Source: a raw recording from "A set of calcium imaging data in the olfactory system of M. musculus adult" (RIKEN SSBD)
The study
In vivo two-photon GCaMP imaging of the adult mouse olfactory system, from sensory neurons in the epithelium and their axon terminals to mitral/tufted cells in the olfactory bulb. The collection compares activity during nasal airflow (natural breathing, artificial sniffing or continuous flow) and during odors at several dilutions.

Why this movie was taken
It is trial 3 at airflow rate 200 (probably mL/min) in field posterior3, one of repeated trials at rates including 50, 100, 200 and 300. It films mitral/tufted cell dendrites in glomeruli; the GCaMP variant is not recorded. Both panels show the same 509 x 509 µm field (1.99 µm per pixel). Left: fluorescence in gray, fixed contrast. Right: dF/F against the mean of 0-9 s; black no change, red +30%, yellow +80%, white +150% or more, blue -25%, cyan -50%. There are 104 frames, 0.429 s apart, from 0.0 to 44.2 s of a 45 s recording, each a 3-frame running mean. Airflow times are not recorded; an onset near 13 s is only inferred from sampled trials of the series. Motion and bleaching are uncorrected, so shifts can give paired red and blue edges. Sniffs are not resolved; fast flicker or banding may be aliasing.

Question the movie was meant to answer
Does fluorescence in the mitral/tufted dendrites change during the recording with nasal airflow, and if so when, where and in which direction?

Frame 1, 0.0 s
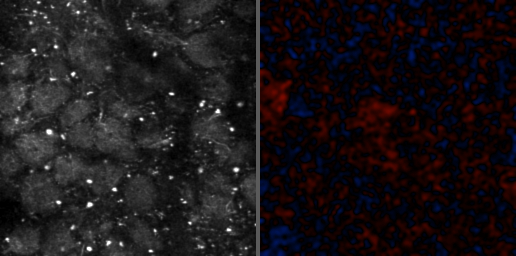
The mitral and tufted cells in this field send their apical dendrite tufts into glomeruli, the round neuropils seen here as dim patches roughly 60-90 µm across. In the mouse, each glomerulus gathers axons from sensory neurons expressing one odorant receptor. Those axons release glutamate onto the tufts, while periglomerular and short-axon cells shape the input through inhibition. The darker gaps between patches are probably unlabelled juxtaglomerular cells and vessels; the bright specks could be GCaMP-filled processes cut in cross-section or autofluorescent deposits.

GCaMP reports calcium entering the dendrites through synaptic receptors and voltage-gated channels. Many olfactory sensory neurons are known to respond to mechanical pressure as well as odor, so airflow alone may excite some glomeruli, while lateral inhibition may silence others. The trial tests which glomeruli change, and in which direction.

For now the dendrites appear to be near rest. Most glomeruli show only mottled noise around baseline, but a glomerulus at the left edge and a central group sit modestly above their 0-9 s mean, and a tuft beside the first sits slightly below. Such glomerulus-sized differences suggest ongoing activity, perhaps breathing-linked, although early bleaching or drift could contribute. No airflow response can be claimed yet.

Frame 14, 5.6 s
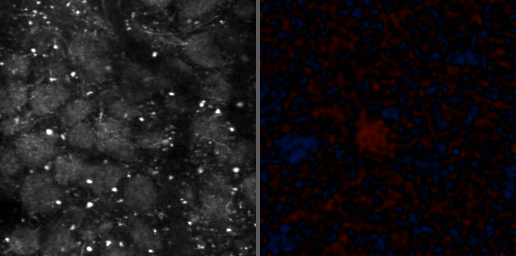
The glomeruli are fluctuating independently before the inferred airflow onset, as expected of a circuit with ongoing background input. The elevated glomeruli of the first frame are back near baseline by 0.9 s, when two glomeruli below the central group dip briefly. The field then stays mostly quiet until 4.7 s, when the large central glomerulus and one near the left edge rise modestly. By 5.6 s the left one has relaxed, the central one remains raised, and the glomerulus below the left one is slightly under its mean.

Each change fills one glomerulus, which fits sister mitral/tufted tufts sharing sensory input and, as known from other work, gap junctions and glutamate spillover. Breathing-linked or spontaneous sensory input probably drives the rises; the dips could be inhibition or simply less excitation. Bleaching cannot explain the renewed central rise, and the stable bright specks argue against large lateral drift. These fluctuations set the background any airflow response must exceed.

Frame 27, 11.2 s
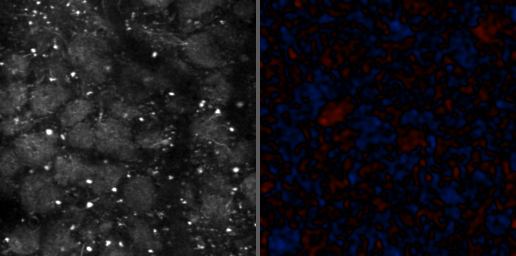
The glomeruli keep fluctuating independently, with no coordinated change yet, consistent with the inferred airflow onset still lying ahead. The large central glomerulus falls back by 6.4 s, rises again at 9.4 s and is slightly below its mean at 11.2 s, so its tufts receive intermittent rather than sustained excitation. The small glomerulus just above and to its left follows its own course: it dips at 7.3 s, when the central one is also slightly low, dips again at 9.4 s as the central one rises, and rises at 11.2 s as that falls.

The lower-left corner glomerulus is modestly raised at 7.3 s, then stays 4-10% below its mean from 8.6 s, with the dip weakening by 11.2 s. That is longer than the other dips and suggests a temporary loss of tonic drive, or inhibition from periglomerular cells after a burst; calcium alone cannot separate these.

Because the two neighbours move together at one moment and apart at others, different inputs explain them more simply than a fixed lateral inhibition. Breathing-locked calcium sampled at about 2.3 Hz could also alias into such slow swings, so their timing should not be read as a true rhythm.

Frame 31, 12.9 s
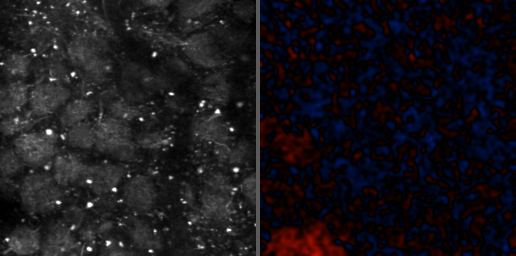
Mitral/tufted dendrites in two glomeruli are now being excited together, ahead of any field-wide change. The left-edge glomeruli begin a very weak rise at 12.4 s. By 12.9 s two adjoining glomeruli in the lower-left corner reach about +10-15%, modest but above every earlier fluctuation, while most of the field stays near its mean. The corner glomerulus was still about 6% below its mean at 11.6 s, so its tufts have swung from low to high calcium in just over a second.

This timing fits the inferred airflow onset, and mechanosensitive sensory neurons could supply the glutamate, though an odor trace or a strong breath could too. The running mean can make the rise look slightly early and gradual.

The small glomerulus raised at 11.2 s relaxes by 12.0 s. The one below the large central glomerulus dips at 12.0-12.4 s and then weakens, so its dip precedes the corner rise and is probably not inhibition caused by it. Persistence will show whether this is a response.

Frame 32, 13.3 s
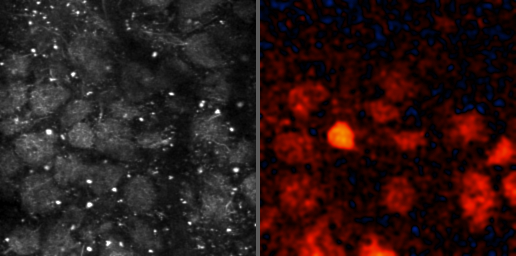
Mitral/tufted dendrites in many glomeruli are now taking up calcium almost together, the widespread response that was missing at 12.9 s. The small glomerulus beside the large central one leads, at roughly +50% and visibly brighter in raw fluorescence. Glomeruli at the right edge, lower right and bottom edge reach about +20-30%, with weaker rises at mid-field and left. Because each image averages three frames, this one-step jump hides a steeper, larger rise.

Such synchrony across separate glomeruli fits a shared drive at the inferred airflow onset, probably glutamate from mechanosensitive sensory axons; repeat trials of this field start at the same moment, which makes a chance breath unlikely, though an odor trace in the stream remains possible. The top of the field is still near baseline, but response strength falls off smoothly toward the top, as expected if the slow scan passed there before the stimulus took hold, so this lag need not mean weaker input. Whole-glomerulus rises argue against simple motion.

The outermost lower-left corner has already begun to weaken while its inner neighbour climbs to about +20%, so only the corner's early rise looks like a possible separate fluctuation. No clear glomerular suppression appears.

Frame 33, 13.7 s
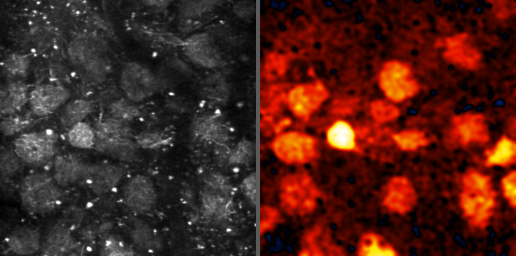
Mitral/tufted dendrites are still being excited, and the response has grown in almost every responding glomerulus. The small leading glomerulus climbs from about +50% to nearly +140%, clearly brighter in raw fluorescence, while the right-edge glomerulus reaches about +80% and the bottom-edge one +60%. The glomerulus above mid-field, barely raised at 13.3 s, is now at +50%, and one at upper right joins. The upper glomeruli probably caught up because the slow scan met the stimulus there one frame later, so they need not respond with a longer neural delay.

The unequal sizes more likely reflect different receptor-specific sensory input and local inhibition; shared airflow drive remains the likeliest cause. The large central glomerulus reaches only about +25% and the two below it stay under +10%, which argues against a global brightness change. The faint rise between glomeruli could be fine dendrites or out-of-focus light.

The lower-left corner has fallen to its mean while its inner neighbour stays near +20%, so these two, which rose together, now separate. No other glomerulus is clearly suppressed.

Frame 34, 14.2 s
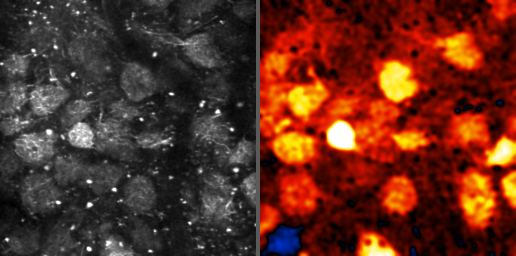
The mitral/tufted network is now splitting into strongly excited glomeruli and one clearly suppressed glomerulus. The small leader passes +150%, the top of the dF/F scale, and still brightens in raw fluorescence. The glomerulus above mid-field climbs to about +95%, the right-edge one to about +130%, and those at upper right and left also strengthen. Mid-field and lower glomeruli gain only 5-20 points, so they are nearing their peaks sooner.

The lower-left corner glomerulus drops to about -14% as its inner neighbour stays slightly raised. The loss fills one glomerulus without a paired bright edge, so motion is unlikely, and the corner falls at this moment in repeat trials too, so it is part of the response rather than a chance fluctuation. Periglomerular or short-axon cells could be inhibiting its tufts or their sensory terminals, or its sensory input may simply have fallen. Under odor, suppressed mitral/tufted calcium nearly always goes with reduced glutamate (PMC8059884), which favours loss of input or presynaptic inhibition.

Many bright specks stay near baseline even inside excited glomeruli, which favours autofluorescent deposits over responsive processes.

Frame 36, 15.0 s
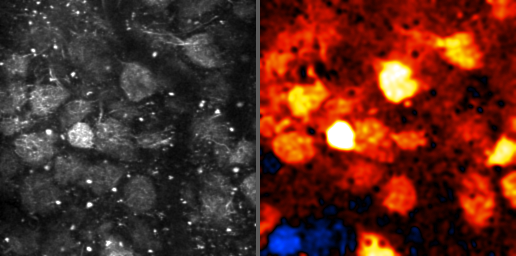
Mitral/tufted tufts are now following different time courses, so the shared onset is breaking into brief and longer-lasting responses. The left lower glomerulus falls from about +30% to under +10%, and the lower-right glomerulus and its neighbour above also weaken, so their peaks were short. The glomerulus above mid-field reaches about +130% by 14.6 s and holds there. The small leader is off the dF/F scale, but its raw fluorescence crests at 14.6 s. The large central glomerulus peaks near +50% at 14.6 s, and the one below it is still rising, to about +30%, the clearest late responder.

Because neighbours move in opposite directions, bleaching or a global brightness change cannot explain the decay. Brief sensory input, adaptation, or GABA release from periglomerular cells onto sensory terminals and tufts could, with GCaMP's own decay smoothing the fall.

Suppression also spreads: the corner glomerulus drops to about -20%, and the one beside it, excited at onset, dips below its mean from 14.6 s. This switch after excitation fits delayed inhibition, though loss of tonic drive remains possible.

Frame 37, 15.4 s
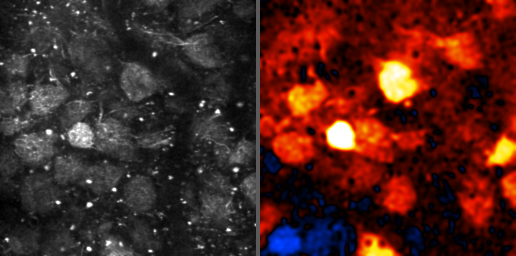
The mitral/tufted response has passed its crest in almost every glomerulus and is relaxing at different rates. Tufts at upper right lose calcium fast, falling from about +65% to near +40%, and those at lower right also drop. The left glomeruli decline too, the upper-left one more slowly. The glomerulus above mid-field eases only slightly, to about +120%, whereas the right-edge one falls from about +110% to +95%. The small leader stays above the dF/F scale, but its raw fluorescence has begun to sink since 14.6 s, so even the strongest tufts are past their peak.

The large central glomerulus and the one below it also fade, so the latter's late rise was brief. Calcium clearance probably now exceeds entry as sensory input adapts or inhibition builds, though an end to the stimulus would look similar.

Suppression persists in the lower-left corner and its neighbour, with little further deepening, even as excitation fades. That fits lasting inhibition or lost tonic drive. The weak dips between nearby glomeruli are patchy and near noise.

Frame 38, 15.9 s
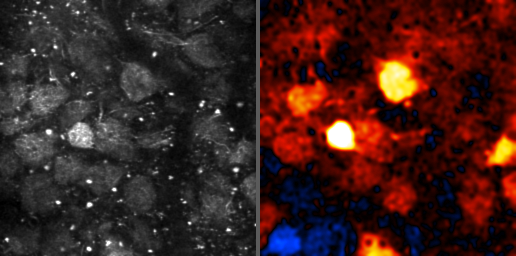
Mitral/tufted tufts at upper right have almost stopped responding: their calcium has gone from a peak of about +80% at 14.6 s to near +13%, close to the surrounding level, in about 1.3 s. Entry there must have nearly ceased, leaving clearance and indicator decay to bring the signal down, so this glomerulus gave a brief onset response. The lower-left-side and lower-right glomeruli, the large central one and the group beside it also relax, whereas the glomerulus above mid-field eases only to about +105% and the right-edge one to about +85%. The small leader remains off scale but continues to dim slowly in raw fluorescence. One indicator reports all of these, so the different decay rates probably reflect sustained sensory input in some glomeruli and adaptation or GABAergic inhibition in others.

Suppression is widening slightly: the glomerulus above the dimmed corner pair, excited at onset, now dips weakly as a whole, so some of the patchy dips at 15.4 s were its beginning. Lateral inhibition or loss of tonic drive could explain this; the corner itself holds just above -25%.

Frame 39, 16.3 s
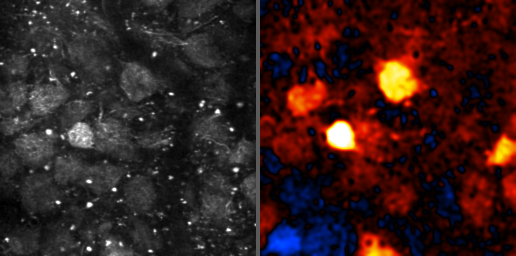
Mitral/tufted activity is narrowing to a few persistently excited glomeruli as the weaker responses fade. The glomerulus left of the small leader drops from roughly +25% to +15%, and the group on the leader's other side and the lower-right glomeruli also lose calcium. The upper-left glomerulus declines gently to about +40%, the right-edge one to about +70%, and the one above mid-field to about +90%. The leader remains above the dF/F scale, yet its raw fluorescence has lost nearly a quarter of its peak gain, so it too is adapting.

Continued sensory drive probably sustains the strongest tufts, while adaptation or presynaptic GABA inhibition has cut entry in the others. A larger peak would also outlast a small one with the same clearance, so slow decay alone does not prove ongoing input.

The lower-left suppression neither recovers nor clearly deepens while excitation shrinks, so it does not simply track the current overall excitation. Its level is nearly flat, without the swings this glomerulus showed before onset, as if its ongoing activity had been almost silenced. Lasting inhibition or lost tonic drive remain possible.

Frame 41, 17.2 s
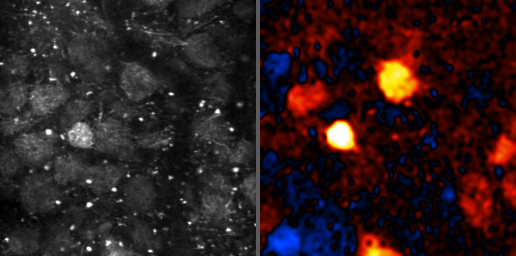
Mitral/tufted activity keeps narrowing, but the lower-right glomerulus has stopped fading and is perhaps weakly re-excited. Its tufts edge up from about +15% to nearly +20%, while the right-edge glomerulus just above falls from roughly +70% to +40%. Different courses in such close neighbours rule out a shared brightness shift. They probably reflect renewed sensory input or released inhibition in one glomerulus, and adaptation in the other, but the lower-right gain is small.

Elsewhere calcium clearance still outpaces entry. The group beside the small leader returns almost to its mean, and the glomerulus above mid-field eases to about +80%. The leader's saturated dF/F hides its decline, but its raw fluorescence has lost about a third of its peak gain and is now levelling off.

Weak dips grow in the glomerulus just above the leader and in one near the upper left edge, both excited at onset, while the lower-left corner stays suppressed. Delayed lateral inhibition fits, especially beside so active a glomerulus, but a loss of tonic drive would look the same.

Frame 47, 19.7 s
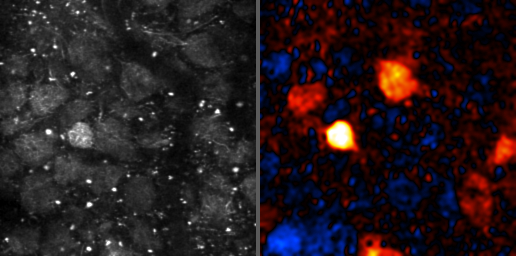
Mitral/tufted tufts that stay excited are now losing calcium slowly, while the lower-right glomerulus fluctuates rather than mounting a lasting second response. Its tufts hold near +15-20% to 17.6 s, sink almost to the surrounding level by 18.9 s, then regain roughly +12-15% by 19.7 s. The right-edge glomerulus just above stays near +40-45% throughout, so these swings are local. Repeat trials at this rate also show this glomerulus swelling near 19.5 s, so paced input is likelier than random bursts; aliased sniff-locked activity could produce it, so the interval is not a rhythm.

The glomerulus above mid-field eases from about +80% to +50%, and the bottom-edge one also declines. The small leader holds nearly steady in raw fluorescence from 17.2 to 18.9 s and then dims again. This slow tail, after the fast early losses elsewhere, suggests weakening but continuing drive.

A weak dip appears in the lower-central glomerulus from about 18.0 s, and the lower-left corner stays flat just above -25%. Suppression therefore outlasts the peak of excitation, fitting sustained inhibition or lost tonic drive, though slow bleaching could contribute to the weakest dips.

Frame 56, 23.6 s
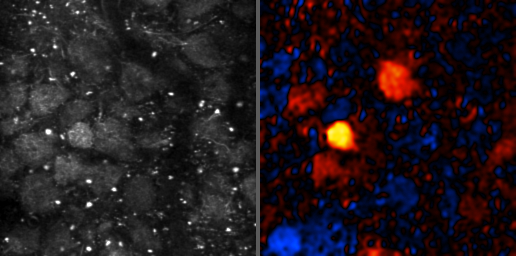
Mitral/tufted tufts in the excited glomeruli lose drive more quickly at the end of this interval, while a different glomerulus becomes active. The small leader drops below the top of the scale by 20.6 s and then holds nearly steady. Between 23.2 and 23.6 s it falls from about +110% to +85%. The glomerulus above mid-field, the upper-left one and the right-edge one also lose calcium in that last step.

This shared drop after a slow tail suggests that the common input is ending. Airflow is probably stopping, about 10 s after the inferred onset: repeat trials at this rate drop at the same time, which a chance lull in breathing would not do.

Just below the leader, a glomerulus is barely raised from about 22.3 s and reaches roughly +18% by 23.6 s, brighter in raw fluorescence too. Its opposite direction rules out a global brightness change, and it rises at this same time in repeat trials. An offset response, through release from inhibition or sensory input sensitive to a change in flow, therefore fits best; the faint earlier creep is within ordinary fluctuation.

The lower-left corner stays slightly above -25%, so its suppression has not yet lifted.

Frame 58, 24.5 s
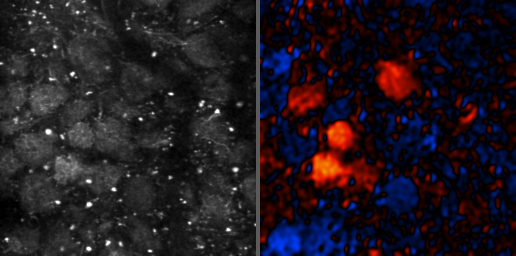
Mitral/tufted tufts of the small leader are rapidly losing their drive, while those of the glomerulus just below accelerate into a response of their own. The leader falls in two steps from about +85% to near +40%, more than halving in under a second, as expected if calcium entry nearly stops and clearance plus indicator decay set the pace. The right-edge and bottom-edge glomeruli drop close to their means and the one above mid-field eases to about +20%, but the upper-left one barely changes.

The glomerulus below the leader climbs to about +50%, clearly brighter in raw fluorescence, and its neighbour toward mid-field joins weakly. The same rise at the same time in repeat trials makes this an offset response rather than an independent burst. Falling airflow could release these tufts from inhibition, or their sensory axons could respond to the change in flow. In a trial at rate 50 the leader was already nearly quiet by this time, yet the rise was just as large, so release from the leader's own inhibition is unlikely to be the trigger.

The lower-left corner shows at most a slight recovery, so any release from inhibition is selective.

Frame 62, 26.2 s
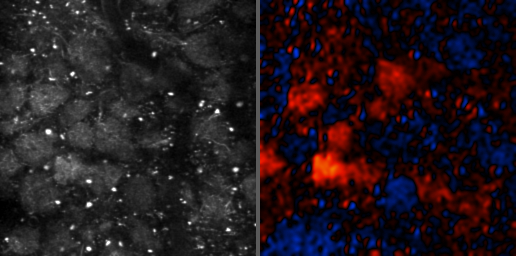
The network is moving from airflow-like excitation into an aftermath in which some tufts lose calcium while others recover or become active. The small leader slows its fall, from about +40% to +20%, and the glomerulus above mid-field also declines. Both probably receive little fresh drive, so clearance and indicator decay dominate. The upper-left one stays near +20%, so some input may persist there.

The glomerulus below the leader holds near +50% to 25.3 s, then eases to about +40%. A left-edge glomerulus climbs steadily from about 24 s to near +25%, one between the leader and the glomerulus above mid-field reaches about +12%, and lower-right tufts rise weakly. Repeat trials show the same late risers at the same time, so these are offset responses, through disinhibition or sensory input at a flow change, rather than chance bursts.

The lower-left corner recovers from about -18% to -8%, and the upper-left-edge dip also lifts, so release there lags the shared drop. The lower-central glomerulus stays weakly suppressed and new weak dips appear toward the right, so inhibition or lost tonic drive is not lifting everywhere.

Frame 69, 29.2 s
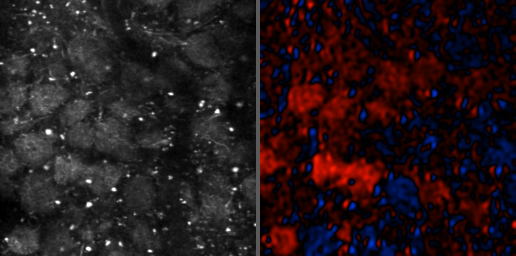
Mitral/tufted tufts suppressed during the response are being released, some past baseline, while the main excitation ends. The lower-left corner glomerulus recovers steadily, reaches its mean near 28.3 s, then climbs to roughly +15% by 29.2 s, brighter in raw fluorescence too. The one just above the small leader also swings from a weak dip to about +15%. Returning tonic drive, loss of inhibition or rebound firing could explain this. Repeat trials show the corner returning to its mean at a similar time and also passing it, so the release belongs to the stimulus aftermath rather than to a spontaneous burst. The glomerulus beside the corner still dips, as does the lower-central one, so release is local.

The leader sinks to about +10% by 28.3 s and the glomerulus above mid-field keeps fading, as expected once drive has largely ceased.

The glomerulus below the leader eases from about +40% to +25%, while its mid-field neighbour strengthens only slightly, to about +20%. Their staggered timing suggests separate inputs or inhibition rather than one shared offset pulse.

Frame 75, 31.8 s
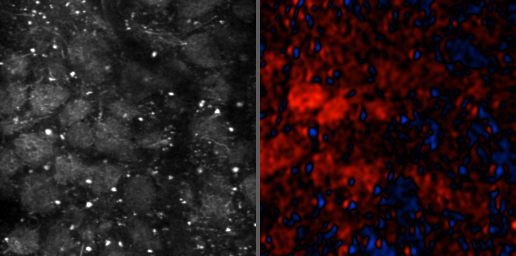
Late activity is shifting between glomeruli rather than simply dying away. Mitral/tufted tufts below the small leader lose calcium, from about +25% to +12%, and their mid-field neighbour from about +20% to +15%. Meanwhile the glomerulus just above the leader strengthens in 30.5-31.3 s to about +25%, then levels off or eases slightly. The upper-left one, still raised from the main response, also gains, to about +25%, and the glomerulus left of the leader rises weakly.

The upper-left gain means drive there has been renewed, not merely cleared slowly. The glomerulus above the leader had dipped during the response, so release from inhibition or rebound could contribute, but some 7 s after the shared drop, and with timing that varies between repeat trials, spontaneous or breathing-linked sensory input is at least as likely.

The lower-left corner eases to about +8% but does not fall back to its mean, so its tufts remain more active than before the stimulus. The dip beside it lifts, while the lower-central one weakens but persists; slow bleaching could add to that remainder.

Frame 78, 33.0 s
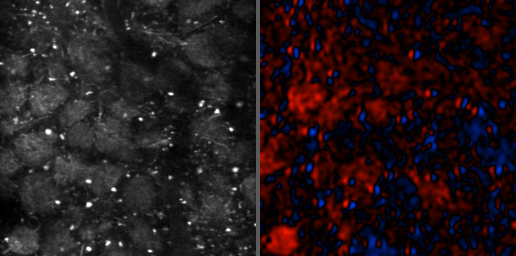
Mitral/tufted tufts in the lower-left corner glomerulus are excited again, while most other late activity subsides. Their calcium rises from about +8% to +17% by 32.2 s, reaches just over +20% by 32.6 s and holds, with a matching gain in raw fluorescence. The rise fills the glomerulus without a paired dark edge, so motion is an unlikely cause.

No dip immediately precedes this second burst, but it rides on a level that has stayed above baseline since the suppression lifted. Repeat trials also hold this glomerulus above baseline now, with peaks at differing moments. That pattern suggests a raised state after airflow, through returned tonic drive or lingering disinhibition, on which intermittent, perhaps breathing-linked, sensory input is superimposed.

The glomerulus above the small leader falls from about +25% to +10%, mostly by 32.6 s, and the upper-left one eases to about +17%. Tufts below the leader and their mid-field neighbour also fade, probably as input wanes and clearance dominates. The lower-central dip weakens further, which argues against bleaching as its main cause, but a weak dip persists near the right edge.

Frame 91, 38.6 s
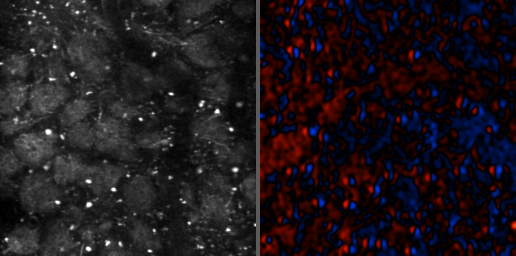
Mitral/tufted activity is subsiding into local, asynchronous bursts, with no second network-wide response. The left-side glomerulus below the upper-left one holds near +10% from 34.8 s, jumps to roughly +23% at 37.8 s and halves by 38.6 s, with a matching gain and loss in raw fluorescence. Its neighbours do not share the jump, and no repeat trial shows it at this time, so its own sensory axons probably delivered a brief, unprompted burst of glutamate.

The upper-left glomerulus fades from about +17% to +5%. The adjoining one, toward the centre, stays near +10-15% until about 37.8 s and then weakens, so inputs to these neighbours differ.

The lower-left corner loses half its burst by 33.9 s, partly regains it at 34.8 s and again near 36.5-37.3 s, and ends near +6%. This repetition supports intermittent, perhaps breathing-linked input on top of a fading raised level, though aliasing hides its true rhythm.

Weak dips of about 5% persist near the right edge and extend toward the upper right. Lost tonic drive or lasting inhibition could explain them, but so late in the trial bleaching could contribute.

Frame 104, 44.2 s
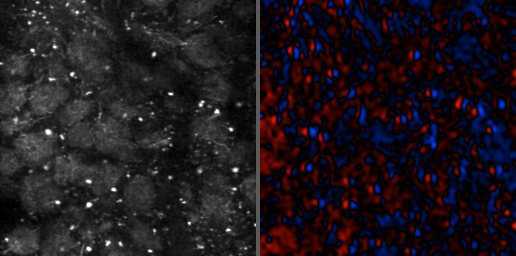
The mitral/tufted network ends the trial in scattered local activity, with no second network-wide response. Tufts in the small glomerulus above and left of the large central one rise to about +17% at 39.5 s and fade to near +5% by 42.5 s, while the left-side glomerulus loses the rest of its burst. The lower-left corner weakens to its mean at 42.0 s, then rises to about +13% at 43.3 s and only slightly eases. These separate timings fit brief glutamate input from each glomerulus's own sensory axons, perhaps breathing-linked.

The large central glomerulus dips weakly from 43.3 s, and the right-side dips persist. Inhibition, lost drive or bleaching could explain them. Slight drift pairs edges at the specks but cannot fill whole glomeruli.

Overall, the dendrites show a strong, uneven calcium rise at about 13-23 s, with localized suppression, then offset responses and a slowly fading aftermath; all three recur at the same times in repeat trials, so they are probably airflow-driven. The last small bursts are different: they are brief and local, like the background activity before onset.

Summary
Mitral and tufted cells receive glutamate from sensory axons in glomeruli, each normally serving one odorant receptor, while juxtaglomerular interneurons adjust the input. GCaMP reports the resulting dendritic calcium. Until about 12 s, glomeruli fluctuated weakly (mostly within 10%) and independently. At 13.3-13.7 s many rose almost together, and the small leader passed +150% by 14.2 s, cresting at 14.6 s. The response then diverged. Upper-right tufts relaxed within about 2 s, while the leader, the glomerulus above mid-field and the right-edge one declined but stayed active for longer, probably through sustained input. The lower-left corner fell from 14.2 s to a flat level near -22%, consistent with lost tonic drive or inhibition. The remaining excitation dropped together at 23.2-24.5 s, as the glomerulus below the leader rose to about +50%. The corner recovered by 28.3 s and then passed its baseline. Small, local bursts continued to 44.2 s, with most glomeruli near baseline and the corner slightly raised.

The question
Dendritic fluorescence clearly changes during the recording, with timing that points to nasal airflow. Many glomeruli across the field brighten from 13.3 s, as 13.7 s shows. By 16.3 s strong increases remain in a few, while the lower-left group falls below baseline. The main excitation fades after about 23 s, and 26.2 s shows its remnants beside offset responses and persistent dips. Glomerulus-sized changes in opposite directions rule out motion or bleaching as the main cause. Four other trials of this field, three at this rate and one at rate 50, begin at the same time with the same excited and suppressed glomeruli, so a chance breath is unlikely; at rate 50 the sustained part is much shorter. In other work airflow alone drives sensory axons in about half of glomeruli and mitral dendrites in about 80% (PMC13116878). Without recorded flow or an odor control, mechanical drive and residual odor in the stream cannot be separated.

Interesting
1. Some glomeruli switch from excitation to suppression. The lower-central one and two at lower left are raised at 13.7 s; the lower-left pair is below its mean by 16.3 s, the lower-central one by about 18 s. This could be delayed GABAergic inhibition or lost tonic drive; for odors, suppressed calcium usually accompanies reduced glutamate (PMC8059884), favouring loss of input. The switch is fairly certain, its mechanism is not. Glutamate imaging with local GABA receptor block would test it.

2. The glomerulus below the leader is active mainly as the shared response ends (from 23.6 s, peaking near 25 s). It does so in all five trials, even at rate 50, where the leader was already nearly quiet, so a true offset response is likely and release from the leader's inhibition is not. Input sensitive to flow change or wider disinhibition could explain it. Varied flow durations would test it.

3. The lower-left corner is suppressed during the response, loses its usual fluctuations there, and is raised afterward in every trial, so airflow probably silences ongoing activity that then returns enhanced. The pattern is clear; rebound, disinhibition and renewed sensory drive remain open. Faster imaging with respiration recording and naris occlusion would test it.

